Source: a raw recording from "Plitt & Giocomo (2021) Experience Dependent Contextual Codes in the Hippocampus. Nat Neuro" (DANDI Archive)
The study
Head-fixed mice run virtual linear tracks whose appearance can be blended between two extremes (morph 0 and morph 1) while hippocampal CA1 is imaged by two-photon microscopy through an implanted cannula. It asks how prior experience shapes the way CA1 represents position and context.

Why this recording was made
One of many sessions; nobody chose the clip for what it shows. Awake male mouse R3 (CaMKII-cre), Rare morph group, trained largely on the extremes. Excitatory neurons express GCaMP6f (brighter as calcium rises). Left: fluorescence. Right: same field, rise above each pixel's clip median divided by local noise; bright spots are active cells, fine speckle is noise. 140 frames, about 0.32 s apart, 0 to 44.95 s; each averages 5 raw frames, with 2x2 binning, alignment and smoothing over neighbouring frames, so brief events are blurred and steady brightness is suppressed at right. No scale. Lap 107 (morph 1) 2.8-30.3 s; lap 108 (morph 0.5) from 32.5 s to past the end; between laps otherwise. Rewards at 18.2 s (282 cm) and 43.7 s (329 cm), with licking 18.2-19.1 and 43.7-44.4 s. Running is slow or halted about 8-14 s and 22-26 s.

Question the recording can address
Which CA1 cells are active, when, and does their activity relate to track position, running, reward or track appearance?

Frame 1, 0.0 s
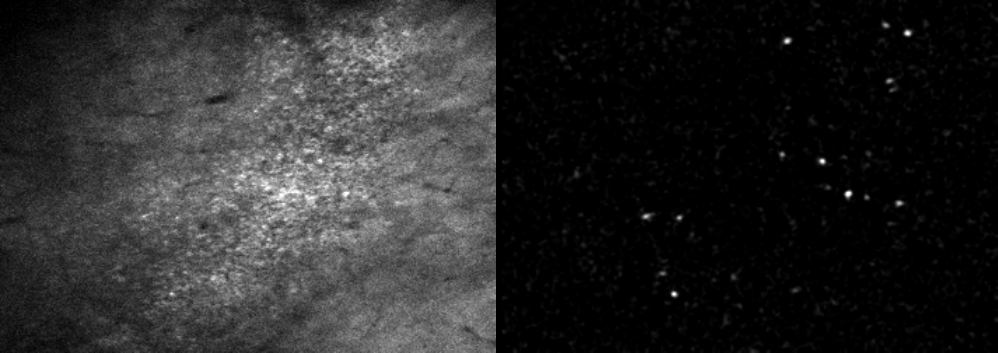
The mouse's CA1 pyramidal neurons sit in a thin, curved sheet, and the imaging plane cuts through it so that densely packed, GCaMP6f-expressing cell bodies form a granular diagonal band. The smoother tissue on either side is probably neuropil, the dendrites and axons above or below the cell layer, and the dark streaks are probably blood vessels. When a pyramidal cell fires, especially in a burst, calcium enters through voltage-gated channels and GCaMP6f brightens, then fades over several hundred milliseconds, so each spot reports recent spiking rather than single spikes. In other work, many of these cells act as place cells: inputs from CA3 and entorhinal cortex, held in check by local inhibition, let each fire in a restricted part of an environment, and a changed context can reassign which cells fire. The experiment asks how that map treats a familiar extreme (lap 107) and then an intermediate track (lap 108) in a mouse that rarely met intermediates.

The animal is now between laps, yet CA1 is not silent: about ten well-separated cells stand above their own baseline, including two strong ones near the middle of the band, while most of the population is quiet. This sparse, scattered activity is typical of CA1. One frame cannot tell whether it carries over from the previous lap's end, reflects the between-lap state or is spontaneous.

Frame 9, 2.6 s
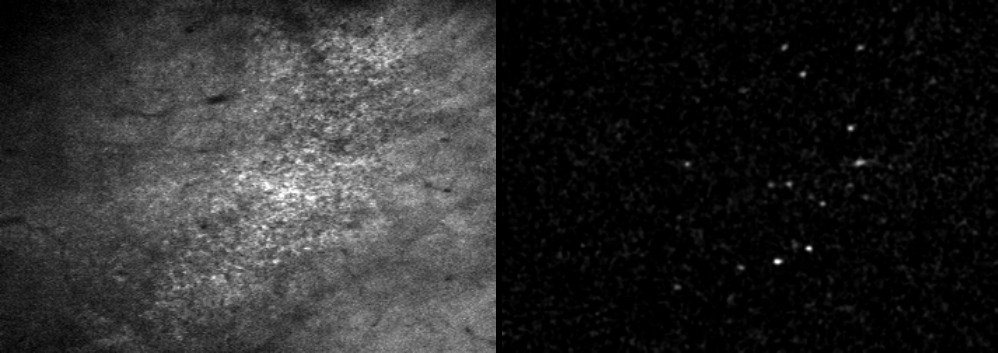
CA1 has swapped most of its active cells within about two and a half seconds, while the mouse is still between laps. The two strong mid-band cells have largely faded by 1.0 s, roughly the time GCaMP6f needs to clear once firing stops. A cell lower in the band switches on around 1.3 s and stays active, joined by a close neighbour by 2.3 s. Higher up, one cell hands over to the cell touching it: both are active at 1.0 to 1.3 s, then only the second. Brain movement would shift every spot together, so these are probably separate neurons. Two more sites rise at 2.3 to 2.6 s.

This staggered turnover, with total activity still sparse, argues against a single synchronous burst. Other hippocampal work finds cells tuned to elapsed time or distance as well as place, so an orderly sequence is possible, but one pass cannot separate it from spontaneous firing. The latest cells may anticipate the track; only repetition at lap 108 could suggest so.

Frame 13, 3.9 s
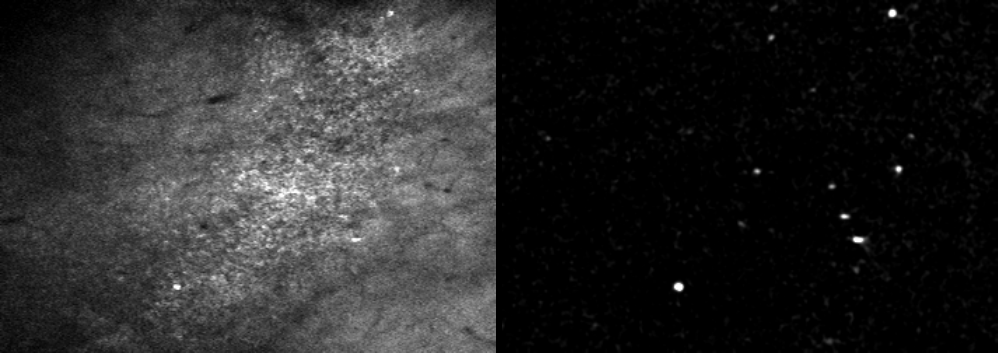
CA1 changes its active cells again as lap 107 begins, and a few neurons now respond much more strongly than any did between laps. The pair lower in the band weakens at 2.9 s and is gone by 3.2 s, while a cell at the band's lower end switches on at about 2.9 s and stays high through 3.9 s. A cell at the opposite end builds more gradually, then two neighbours along the band's flank rise one after the other, at 3.6 and 3.9 s. The strongest stand out even in raw fluorescence, so they probably fired bursts.

These could be place cells with fields near the track's start, driven by its visual cues and by running. Lap onset changes scene, position and perhaps movement together, so tuning to any of these would look alike. A faint trace of the first cell at 2.6 s may be temporal smoothing, so whether it slightly preceded the lap is unclear. Lap 108's start, at morph 0.5, offers a comparison.

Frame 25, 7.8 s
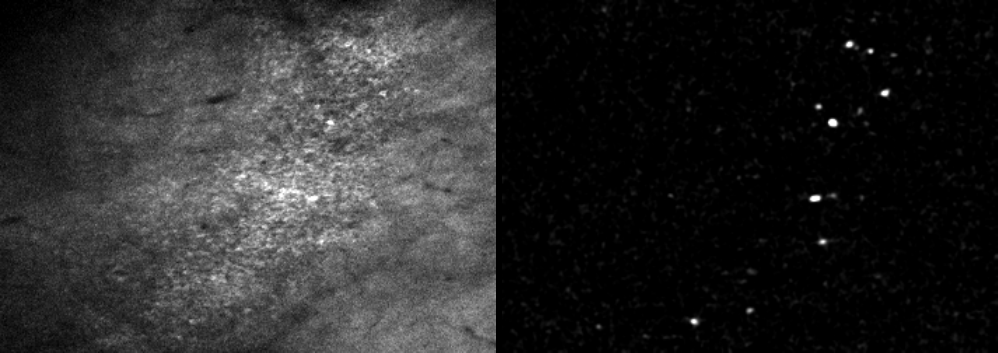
CA1 passes activity from the lap-onset cells to a new set as the mouse moves into lap 107, as place cells with successive fields would do. The strong cell at the band's lower end has switched off by 4.5 s, while another flares closer to mid-band and a weaker neighbour follows by 5.2 s. The upper-end cell drops out by then too, and the flank cell outlasts its partner before fading by 5.8 s. Only weak signals remain at that point, so strong firing is not continuous in the imaged cells, perhaps because none has a strong field there.

A second group then builds: one mid-band cell strengthens from 6.5 to 7.8 s as its close neighbour fades, and a cell higher up is strong from 7.1 s. Successive cells are scattered rather than swept along the band, consistent with CA1's known lack of fine place-field topography.

Elapsed time or speed could still explain this order. The slowdown starting near 8 s will help: position-driven cells might persist if the mouse stops inside their fields, although immobility often weakens place firing.

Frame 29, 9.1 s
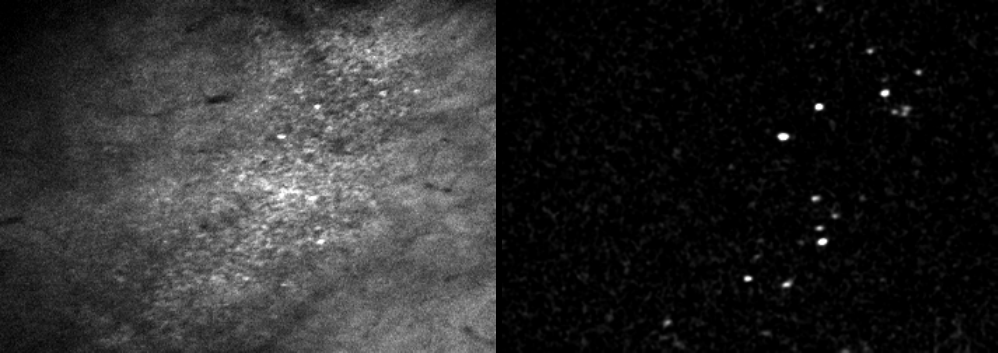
CA1 hands over to another set of cells just as the mouse slows, and that set then changes much less. The cell above mid-band that led the previous group fades after 8.1 s and is almost gone by 8.7 s, and the strong mid-band cell dims on a similar schedule, both plausible as calcium clearance after firing ends. Meanwhile a neighbour of the first cell strengthens, another nearby switches on at 8.1 s, and a lower cell and an upper-band cell, both already rising at 7.8 s, become strong. These four remain high through 9.1 s. Of two cells farther down the band, one is still building at 9.1 s, while the other has already passed its peak.

This is what position-driven cells might do if the mouse slowed inside their fields: the sequence stalls and the current cells keep firing. But the plateau lasts under a second, so slow GCaMP6f decay could account for part of it, and some cells may instead respond to slowing itself. The staggered onsets fit a single synchronous population burst poorly. Whether these cells outlast the halt is the next test.

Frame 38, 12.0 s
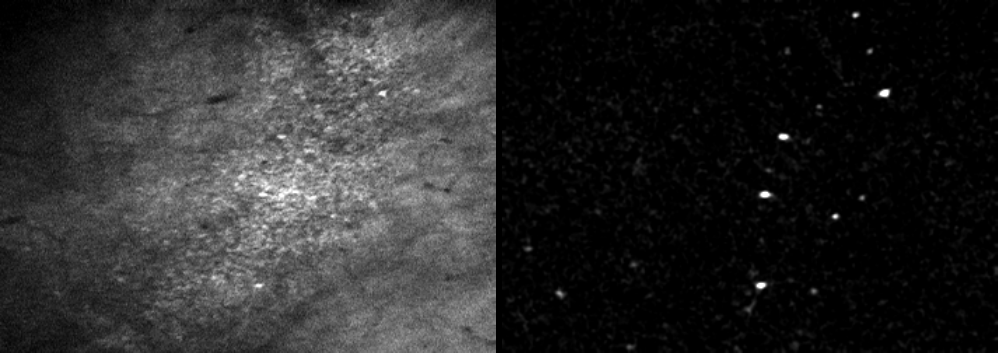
CA1 recruits its largest set of cells so far while the mouse creeps forward, then thins, with a few cells holding throughout. About 25 sites are up near 9.7 s, as the mouse advances at 7 to 8 cm/s from roughly 140 to 164 cm, so fast running is not needed for dense activity. One upper-band cell stays strong from 9.1 to 12.0 s, too long for GCaMP6f decay after a single burst, so it probably keeps firing, as a place cell might if the mouse lingered in its field. Its two strong companions hold until 10.7 s, then weaken; the lower one is gone by 11.6 s. The two cells farther down the band that were up at 9.1 s were only brief: one is gone and the other fading by 9.7 s.

Another cell farther up dips at 11.0 s and recovers by 11.6 s, suggesting renewed firing. Several others switch on between 9.7 and 10.3 s, some only briefly, and after a lull near 11.0 s a mid-band and a lower cell become strong by 12.0 s.

Slow creeping through fields could produce this turnover, as could time or immobility signals. Brief reactivation during sharp-wave ripples is known at rest, but calcium this smoothed cannot identify it.

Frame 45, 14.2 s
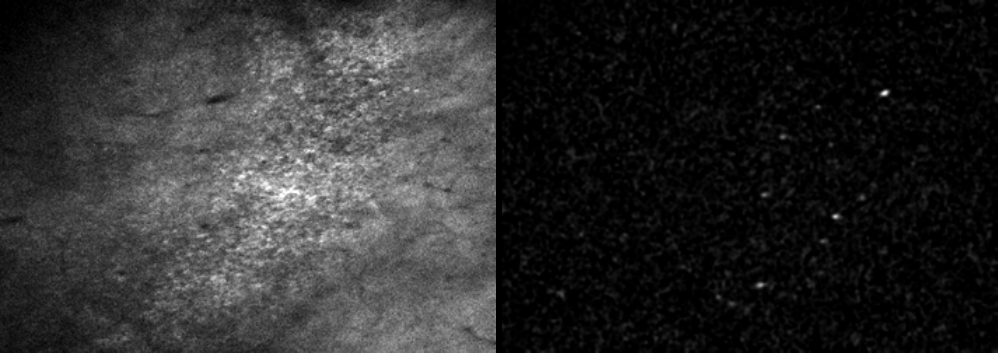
CA1 nearly falls silent late in the slow or halted period, then the same cells begin to return around its end. The four strong cells fade at different times: the upper-band cell and the higher of the two mid-band cells are much weaker by 12.6 s, the other mid-band cell by 12.9 s, and the lowest is nearly gone by 13.6 s. That stagger fits GCaMP6f clearing after each stops firing. By 14.2 s the upper-band cell and a smaller flank cell are clearly up again, and the lowest and mid-band cells faintly, all at sites active at 12.0 s.

A recurring set is what place cells would do if the mouse paused at one spot, lost the drive that running gives, then moved again through the same fields. It fits a purely time-driven sequence less well, since that should bring on new cells. A brief shift in focal depth could also dim and restore the same cells, though the staggered fading makes this less likely.

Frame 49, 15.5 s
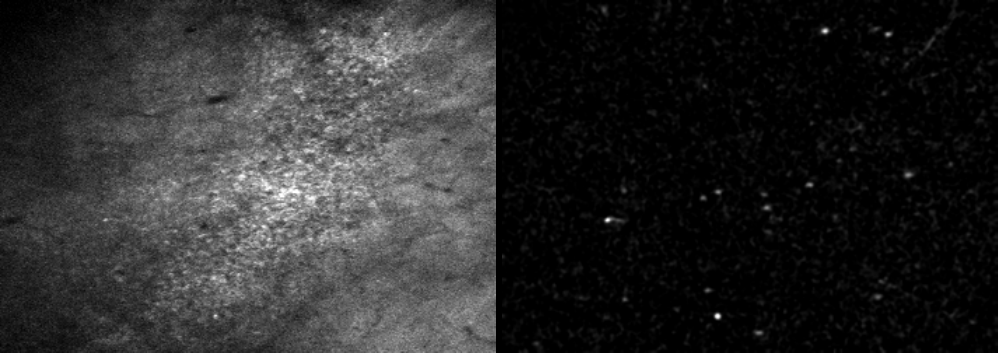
CA1 briefly re-engages its halt-period cells, then replaces most of them within about a second. By 14.6 s roughly nine scattered neurons are up, nearly together. The upper-band and flank cells stay strong to 14.9 s and weaken by 15.2 s, whereas the mid-band cell holds to 15.2 s before dropping. Meanwhile a lower-band cell, faint at 14.9 s, becomes strong by 15.2 s, and two upper-end cells and a site beyond the band's flank stand out at 15.5 s.

The mouse is running again, from 167 cm at 14 s to 225 cm at 16 s, so it could be leaving the fields where it paused and entering the next ones. The near-joint return also allows a brief synchronous event, such as a ripple-associated burst, which this smoothing cannot resolve. At 15.5 s the flank site has a tail and a thin process appears near the upper end. The cell band's texture holds steady meanwhile, so these are more likely active neurites than structures entering focus, although a small focal change cannot be excluded.

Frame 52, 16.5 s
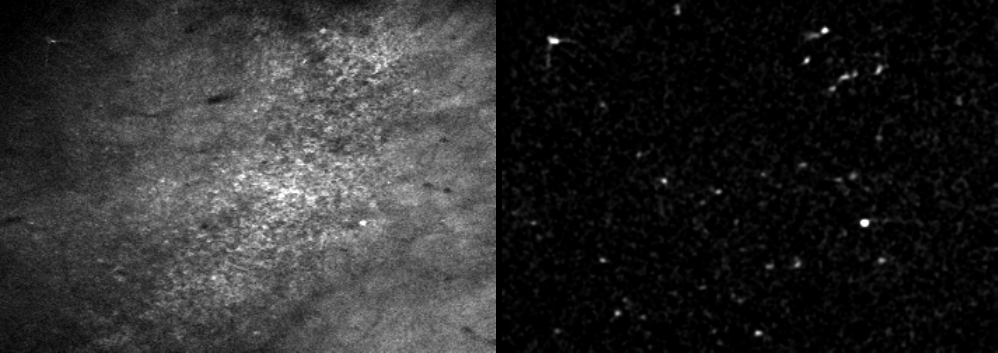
CA1 speeds its turnover as lap 107 continues after the pause, handing over through several strongly active cells within a second. The lower-band cell is nearly gone by 15.8 s, when an upper-end cell and a mid-band cell become strong. Both hold to 16.2 s and weaken by 16.5 s, while a neuron on the band's flank rises by 16.2 s and is intense by 16.5 s, standing out even in raw fluorescence. Such short, staggered activity fits a mouse crossing place fields at running speed. Reward comes only at 18.2 s, so these cells are not responding to its delivery, though approach or elapsed time could drive them.

Active neurites probably explain the elongated signals: the tailed flank site fades while elongated upper-end segments and a distant branched structure appear, each on its own schedule, with the band's texture steady. The branched one may be a dendrite or a displaced excitatory cell.

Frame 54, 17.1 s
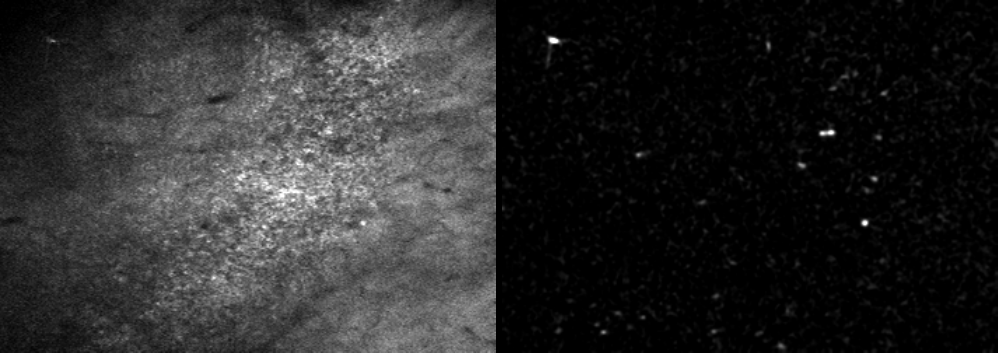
CA1 narrows to fewer strongly active cells as the mouse nears the reward, which is still about a second away. The upper-end neurites and most scattered cells weaken at 16.8 s and are faint or gone by 17.1 s. The intense flank neuron stays high through 16.8 s and is smaller at 17.1 s, as expected if its burst has ended and GCaMP6f is clearing. A new pair of touching spots above mid-band, barely visible at 16.8 s, is strong by 17.1 s. Because the two rise together, they may be two co-active neighbours or the cytoplasm on either side of one cell's nucleus, where GCaMP6f is normally sparse.

The distant branched structure stays strong throughout with its two processes, outlasting the upper-end segments, so it probably belongs to a different neuron that is still firing. The handover fits successive place fields, but on this one approach, position, elapsed time and reward anticipation still coincide.

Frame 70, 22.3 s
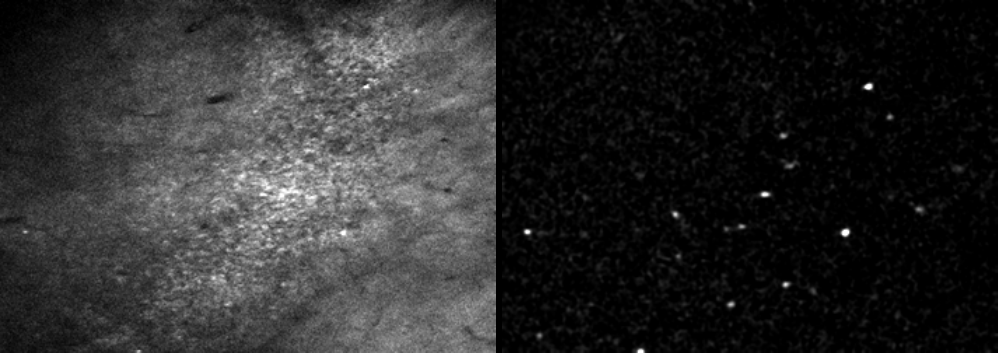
CA1 narrows to almost one dominant neuron around the reward, then hands over to a broader set of cells once the mouse stops licking. The touching pair and the distant branched structure have faded by 18.1 s, when a mid-band cell is intense even in raw fluorescence. It stays so through licking and is weaker by 19.7 s. Its steep rise falls within about a third of a second of delivery at 18.2 s, too close for this smoothed signal to show whether it began on approach or with the reward. A place field near 282 cm would look the same. In other work, when a reward is moved, some CA1 cells keep their distance to it while others keep their track location (PMC12229899). The next reward, at 329 cm, can help separate these.

About ten weaker, scattered cells are up at 19.7 s. Two separate neighbours in the upper band then lead at 20.7 s, near 330 cm, and have mostly faded by 21.7 s. Yet another set is active at 22.3 s as the mouse slows. That turnover fits renewed travel through successive place fields, though time since reward could also drive it.

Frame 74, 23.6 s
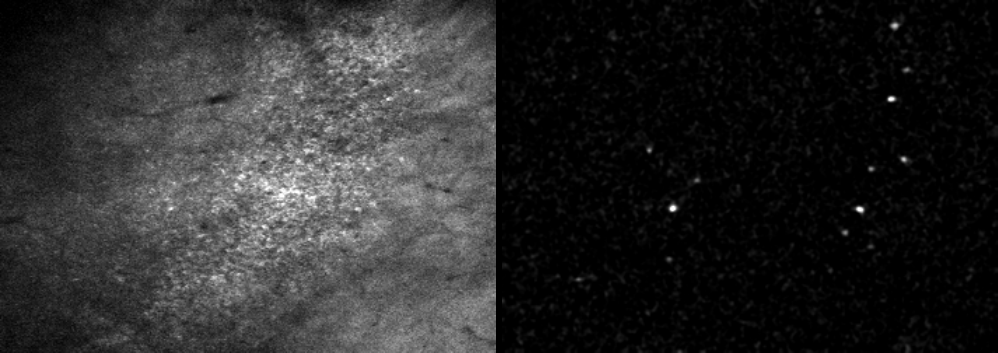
CA1 replaces nearly its whole active set within 1.3 s even though the mouse is nearly stationary. The strong upper-band and mid-band cells dim sharply by 22.6 s, while a lower cell, weak at 22.3 s, becomes intense, holds to 23.0 s and is nearly gone by 23.3 s. The strong flank cell fades more gradually and is still faintly up at 23.6 s, as expected if GCaMP6f is clearing after a large burst or firing is tapering off. After a lull near 23.0 s, new cells build: one in the upper band, one on the band's opposite side and a close neighbour of the fading flank cell. Both neighbours are visible together, so they are probably separate neurons.

Here the sequence does not stall at slowing as it briefly seemed to near 9 s, which weakens the idea that halting simply freezes the active set. The mouse advances only about 5 cm between 22 and 24 s, so crossing successive place fields is unlikely to explain so complete a swap; time-related, immobility-related or internally generated firing is likelier. The mid-band and lower cells also fired during the first slow period and may respond to slowing, but most of the set did not, so no general halt ensemble is evident. Whether the new set persists or returns during this halt may help.

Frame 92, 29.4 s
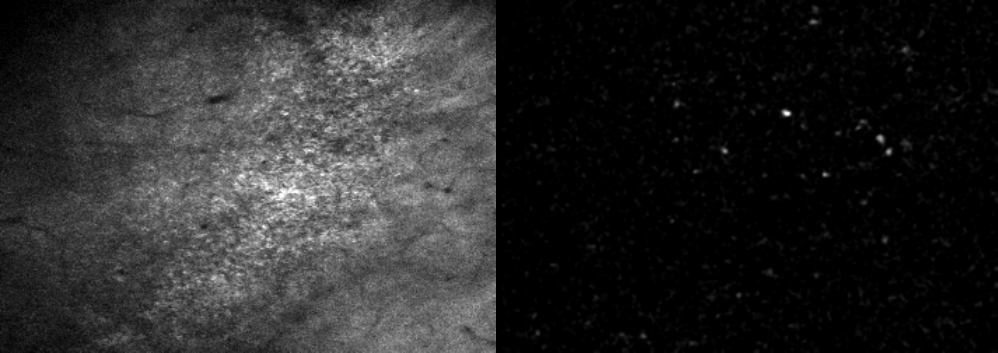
CA1 grows quiet as the halt continues, and activity recovers only sparsely as the mouse begins to move again after about 26 s. Most of the set that was building at 23.6 s has dimmed or gone by 24.6 s, when one neuron beyond the band's upper flank is intense even in raw fluorescence; it is gone by 25.5 s. Only a few, mostly weak cells remain through 26.5 s. Several brighten at 26.8 to 27.2 s, and the lead passes to a mid-band cell at 27.5 s and an upper-band cell at 28.1 to 28.5 s. The mouse moves only from 376 to 385 cm between 26 and 28 s, so the first of these fit movement onset at least as well as successive fields. By 29.4 s, with the mouse running fast, another cell and a close pair on the flank are up, yet few cells are strong at once.

One flank cell dims and brightens at the same site from 23.6 to 28.8 s, far outlasting GCaMP6f decay, so it probably fires repeatedly. It fades by 29.1 s, once the mouse has left the 375 to 385 cm stretch where it lingered. A place field there explains this well, although immobility-related firing that outlasts the halt remains possible. As in the first pause, standing still is followed by quiet, but nearing the track's end could also shape the recovery.

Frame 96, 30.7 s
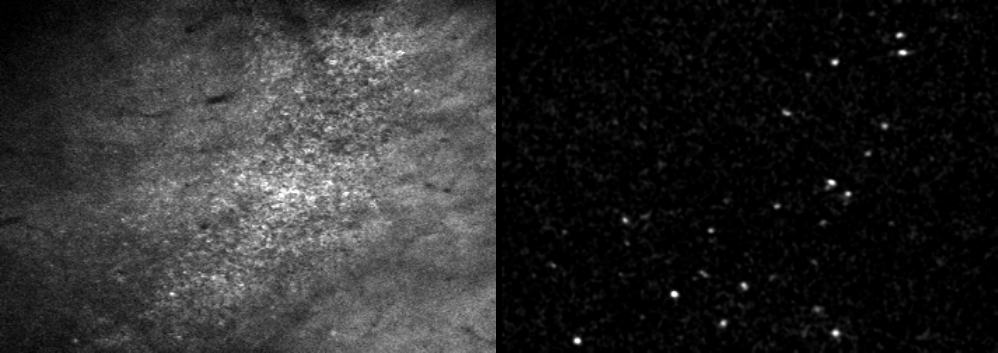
CA1 passes from one dominant late-lap neuron to a broad, scattered set as lap 107 ends at 30.3 s. The upper-band cell that was rising at 29.4 s becomes intense even in raw fluorescence at 29.8 to 30.1 s, holds to 30.4 s, then drops sharply by 30.7 s. It began well before the lap ended, so a place field near the track's end, or activity on approach to it, fits better than a response to the transition itself.

The replacement is staggered. A mid-band cell is strong from 30.1 to 30.4 s, while an upper-end cell and a flank cell, faint before the lap's end, strengthen across it. By 30.7 s more than a dozen sites are up, including several newly strong cells toward the band's lower end. This wider recruitment could reflect the changed scene, a between-lap state or a loosely synchronous event. Background speckle is also stronger, so the faintest sites are uncertain.

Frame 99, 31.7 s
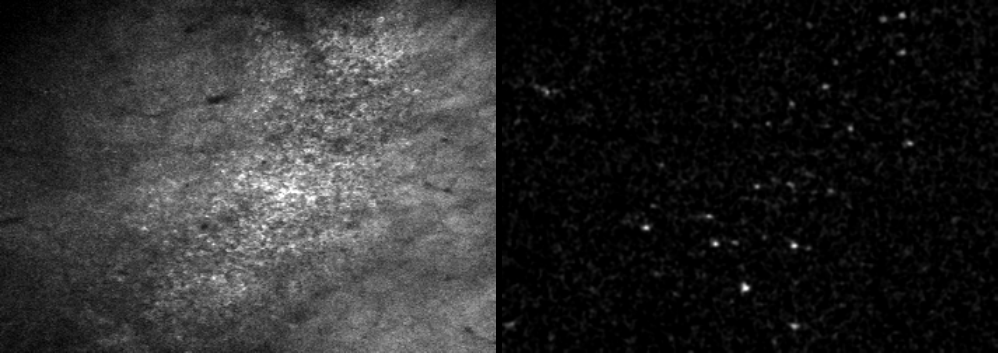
CA1's broad recruitment at the end of lap 107 proves brief, and a smaller, changing set of cells takes over while the mouse is still between laps. Several mid-band and upper-band cells have already dimmed by 31.0 s. Three scattered cells toward the band's lower end stay strong to 31.0 s, weaken together by 31.4 s and are nearly gone by 31.7 s, as expected if they stopped firing at about the same time and GCaMP6f then cleared.

Another lower cell, only moderate at 30.7 s, becomes the strongest at 31.0 to 31.4 s before starting to fade. Two neurons above it appear at 31.4 s and strengthen by 31.7 s, when a third rises on the band's flank.

The shared decline keeps a loosely synchronous event possible for some cells, but the later onsets show that one burst cannot explain all the activity. With no track to cross, continued turnover probably reflects elapsed time, running or internally generated activity.

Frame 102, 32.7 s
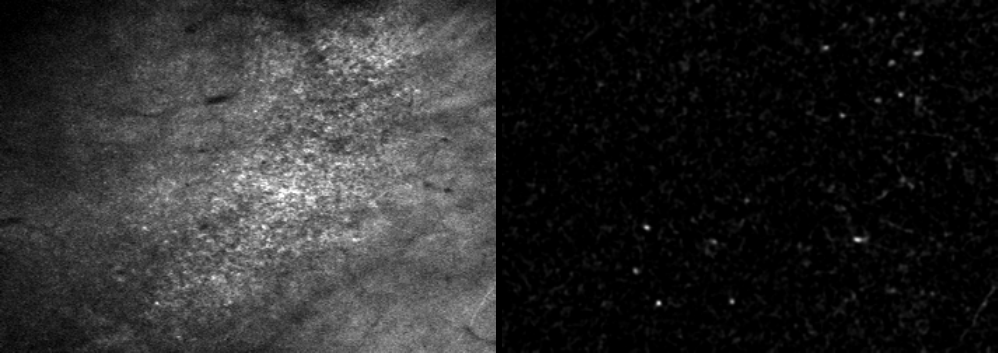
CA1 thins to a few strong cells just before lap 108, then adds a different set as the lap begins at 32.5 s. The strongest between-lap cell drops sharply by 32.0 s and is gone by 32.3 s, as GCaMP6f clears. A neuron on the band's outer flank, already active at 31.7 s, peaks at 32.0 to 32.3 s alongside a lower cell that began rising at 32.0 s. Because both rose before the lap and are weaker at 32.7 s, the morph 0.5 scene did not trigger them.

By 32.7 s an opposite-flank neuron is strong even in raw fluorescence, two lower-end cells strengthen or appear, and several upper-end cells become active. The opposite-flank neuron is the same one that dominated the flank early in lap 107, from 3.6 to 5.5 s. Its return within the first few centimetres of the new lap makes it a good candidate for a start-of-track field shared by both track appearances, although lap onset itself could drive it too. By contrast, the lower-end neuron that was strongest at lap 107's start is silent so far.

Thin processes also emerge beyond the band, one visible in raw fluorescence. They could be active neurites, but their near-joint appearance keeps a slight focal shift possible.

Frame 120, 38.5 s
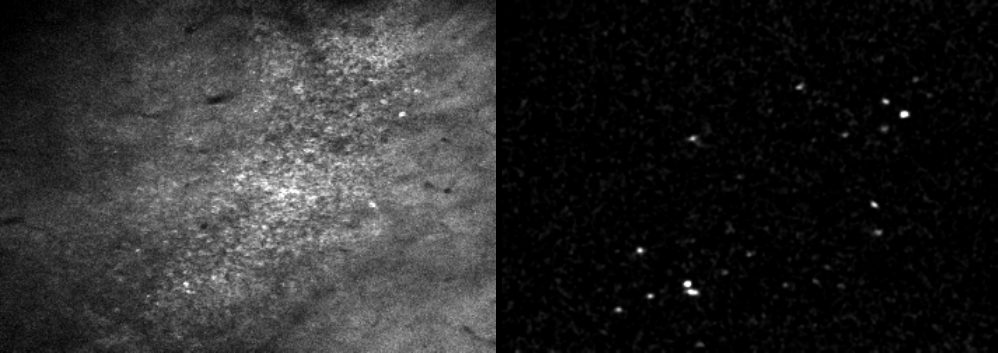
CA1 replays part of lap 107's sequence as the mouse runs into the morph 0.5 track: at least ten neurons fire again, each within about 40 cm of where it fired on the morph 1 lap. The opposite-flank neuron stays strong through 34.6 s and is gone by 35.6 s, spanning roughly the first 60 cm, much as before. Five others peak near 20, 35, 44, 54 and 64 cm, against 17, 24, 54, 62 and 71 cm on lap 107, in the same order; they include the mid-band cell that peaks near 34.3 s. A flank neuron, intense at 36.5 s and fading by 37.5 s, and two cells higher in the band were all active while the mouse crept past 115 to 165 cm on lap 107, and now fire at about 100 to 145 cm.

Recurrence at similar places is what place cells would do. Near the start, elapsed time would give the same order, but the flank neuron appeared about 7 s into lap 107 and only 4 s into this lap, which favours position. The match is partial: the lower-end, upper-end and two other strong cells from lap 107's start stay quiet, through either remapping or lap-to-lap variability.

Other cells are new. The flank neuron's neighbour rises as it fades, so these are separate neurons. An upper-flank cell strengthens by 38.5 s, when a close lower-band pair appears. The thin processes fade by 34.6 s, consistent with active neurites.

